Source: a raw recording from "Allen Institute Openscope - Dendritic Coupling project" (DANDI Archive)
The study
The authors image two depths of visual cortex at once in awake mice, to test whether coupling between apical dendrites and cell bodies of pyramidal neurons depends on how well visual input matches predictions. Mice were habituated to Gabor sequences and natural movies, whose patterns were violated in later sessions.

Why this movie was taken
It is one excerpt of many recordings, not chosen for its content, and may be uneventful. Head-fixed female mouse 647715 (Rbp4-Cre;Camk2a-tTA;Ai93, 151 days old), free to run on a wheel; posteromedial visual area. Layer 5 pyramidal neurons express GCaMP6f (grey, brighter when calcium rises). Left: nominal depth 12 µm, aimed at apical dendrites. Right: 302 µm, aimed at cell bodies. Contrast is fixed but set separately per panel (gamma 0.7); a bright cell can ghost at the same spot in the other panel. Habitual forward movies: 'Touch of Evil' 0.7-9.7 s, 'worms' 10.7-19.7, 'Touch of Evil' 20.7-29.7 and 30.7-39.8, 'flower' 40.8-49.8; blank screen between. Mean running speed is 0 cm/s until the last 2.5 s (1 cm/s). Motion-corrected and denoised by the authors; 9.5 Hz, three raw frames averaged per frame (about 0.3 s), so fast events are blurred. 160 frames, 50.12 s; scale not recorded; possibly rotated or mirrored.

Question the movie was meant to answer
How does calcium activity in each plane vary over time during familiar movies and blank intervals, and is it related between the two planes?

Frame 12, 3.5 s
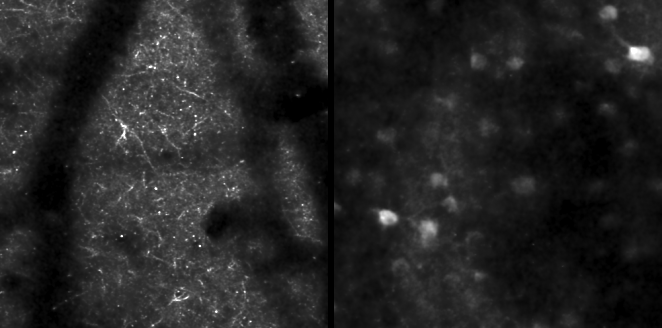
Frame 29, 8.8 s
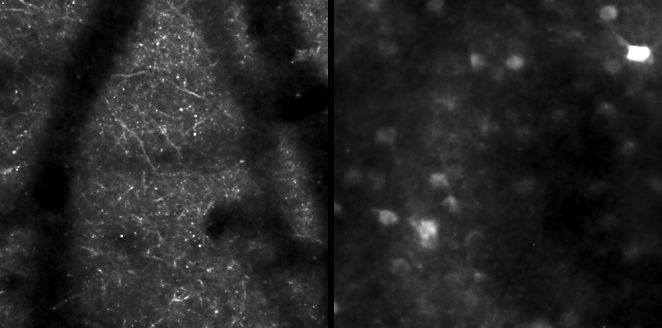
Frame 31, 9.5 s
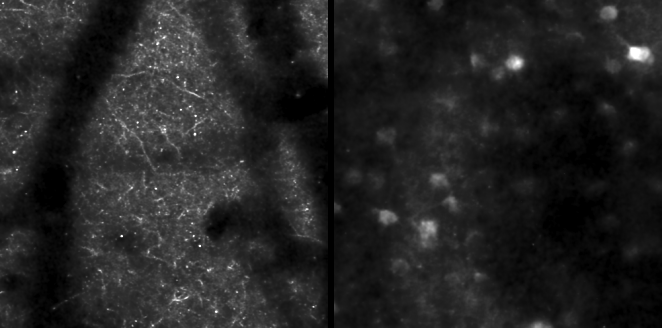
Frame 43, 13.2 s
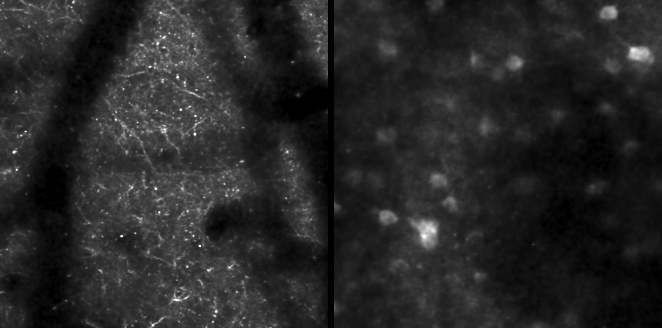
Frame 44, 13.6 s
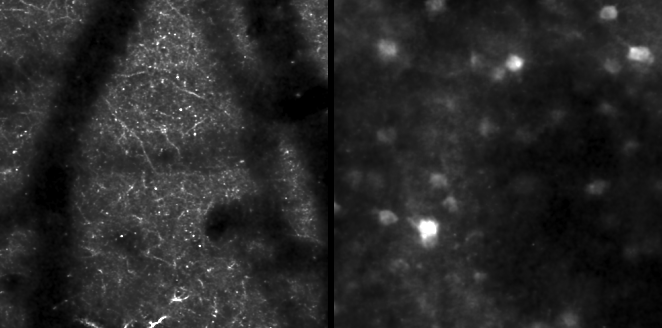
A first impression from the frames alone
Tuft brightness does not scale with somatic brightness in the best-matched dendrite-soma pair. The branch flashes at 3.5, 21.4-21.8 and 32.5-32.8 s, starting each time in the same 0.3 s frame as the faint cell. At 3.5 s the soma rises only weakly, yet the branch is bright. At 35.6-35.9 s the soma is at least as bright as at 32.8 s, yet the branch stays flat. If this is one neuron, weak bursts that fail to back-propagate cannot explain the pattern. The tuft would need its own gate, such as coincident layer 1 input, dendritic inhibition or a dendritic spike. Reports from primary visual cortex describe somatic events that fail to reach the tuft, but here the weakest somatic event goes with a clear tuft event. Common input to two cells remains possible, and the soma is out of focus, so its brightness is an imperfect measure of spiking.

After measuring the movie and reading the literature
A tuft branch ignores its likely soma's biggest events
In one mouse, a fine branch near the brain surface flashed four times in two short recordings, always in step with one deeper cell body, yet it stayed dark in four of that cell's eight flashes, including the three biggest of the second recording; whether branch and cell body belong to one neuron was not traced.

Layer 5 pyramidal neurons send an apical dendrite to the surface, where it ends in a tuft. The usual account of somatic events that miss the tuft is attenuation: small events fade on the way up. The first reader noticed a branch and a faint deep cell that did not follow this rule. The decisive test, tracing the branch to its soma, cannot be run on these excerpts, so everything about a single neuron is inference.

The observation holds. The branch flashes three times, peaking at 3.8, 21.7 and 32.8 s, each time in the same frame as one deep cell. That cell fires a fourth time at 35.9 s, more strongly than in two of the three earlier events, and the branch and its two sister segments stay dark. The weakest somatic event goes with a strong branch event. The image did not shift or defocus and the soma was not clipped; the branch was partly clipped, so only its presence or absence is used.

A recording of the same mouse two days later, under Gabor stimulation, gave an independent test. The branch, relocated by registration, fired once, with the smallest of four events in the same soma, and stayed at baseline during the three larger ones. Together: eight somatic events, four with tuft, and no size threshold that separates them in either excerpt. Of 62 deep positions tested in both sessions, only this soma matches all four branch events.

Are they one neuron? Probably. A process correlated with the soma runs toward the branch, and a spot at that place lies on the line between them. Against this, the spot is absent in the first tuft event, the soma's footprint shifts between events without sorting by tuft, the second-session event followed Gabor onset and was shared by another deep cell, and a loose search over all pairs expects about two chance matches. Correlated input to two cells remains possible, at about 30%.

The cause is untested. Layer 1 input, inhibition, dendritic spikes or unresolved burst frequency could each gate the tuft. The branch reaches its peak relatively sooner in all four joint events, but fast kinetics or clipping explain that too. Denoising and 0.3 s averaging limit timing and amplitude, yet are unlikely to have removed whole branch events.

The phenomenon has precedent. Francioni and colleagues report that nearly all tuft events appear at the soma, that about 40% of somatic events, mostly small, fail to reach the tuft, and that some large ones also fail (PMC6974354). What is left is one putative PM cell in which size has no visible predictive value. The dataset was collected to study such coupling; no paper reporting this pair was found.

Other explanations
1) Two neurons with correlated input (about 30%, including overlapping deep cells under one ROI). For: no tracing; branch silent in half of the soma events; the second-session event peaks at 10.1 s, just after Gabor onset at 9.9 s, and another deep cell (118,232 there) also peaks in that frame; the spot is imperfect; soma footprint varies. Against: unique 4-of-4 match among 62 positions (that other cell is silent at all three main-movie branch peaks, z -1.7 to 0.7); onset counts in that frame are ordinary (3 superficial, 3 deep); a soma-linked process points at the branch; footprint does not sort with tuft presence (event 3, with tuft, resembles event 4, r=0.98) and varies about as much as in several other cells.
2) Size-dependent back-propagation failure plus imperfect soma measurement (about 8%). The soma is out of focus in the main movie and only 3 vs 1 events exist there. Against: in the second session the soma is brighter, and z-motion would have to rescale it more than threefold. A pure size threshold fails in both excerpts.
3) Focus loss, motion, denoising, averaging or crosstalk (about 2%). Against: stable registration, z above 20 for both signals, replication, no ghost. The authors' denoising and the 3-frame averaging cannot be undone here: they blur lag to 0.3 s and can change amplitudes, but are unlikely to erase a branch event of 200+ units while keeping neighbours.

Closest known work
Nearest: PMC6974354 (Francioni et al. 2019, opened). Same: V1 layer 5, soma/trunk/tuft calcium, awake mice; 98.6% of dendritic events pair with somatic ones while about 40% of somatic events do not reach the tuft; tuft-wide signals; explicitly 'relatively large calcium transients in soma and proximal trunk that were not detected in the distal compartment', suggesting active inhibition along the trunk (Fig. 3B,C per text and caption). Left as new: area PM, soma-side and tuft planes about 290 um apart imaged at once, one putative pair seen on two days, and failures that include the largest events while the weakest carry tuft signal (there, failures are mostly small events). Beaulieu-Laroche et al. 2019 is known only as cited there (83.9% and 73.4% pairing). PMC10860604 (opened in part): somata and dendrites change differently over days, different cells. PMC13537764 (opened in part): frontal cortex, tuft and soma encode differently. PMC13050696 (abstract opening only): review of variable back-propagation. PMC13612898 (abstract opening only): tuft spikes with selective synaptic input.

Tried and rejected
Motion or focus loss, repeated frames (none). ROI size (ranking unchanged). Fixed timing in the clip (latencies differ). Footprint sorting of two overlapping somata (shape varies but does not sort with tuft presence). Another deep cell as owner across both sessions (none matches more than 1 of 4 apart from the soma's own spot). Another superficial structure following the soma in rec_15984586 (1 candidate, null median 1). Mass response at Gabor onset (no). An inverse size relation was not claimed: ranks are too few. A hand-placed branch ROI in rec_15984586 missed the branch and was corrected by local registration. Pairs in other mice were too weak. Not runnable: z-stack tracing, full-session traces, un-denoised data.

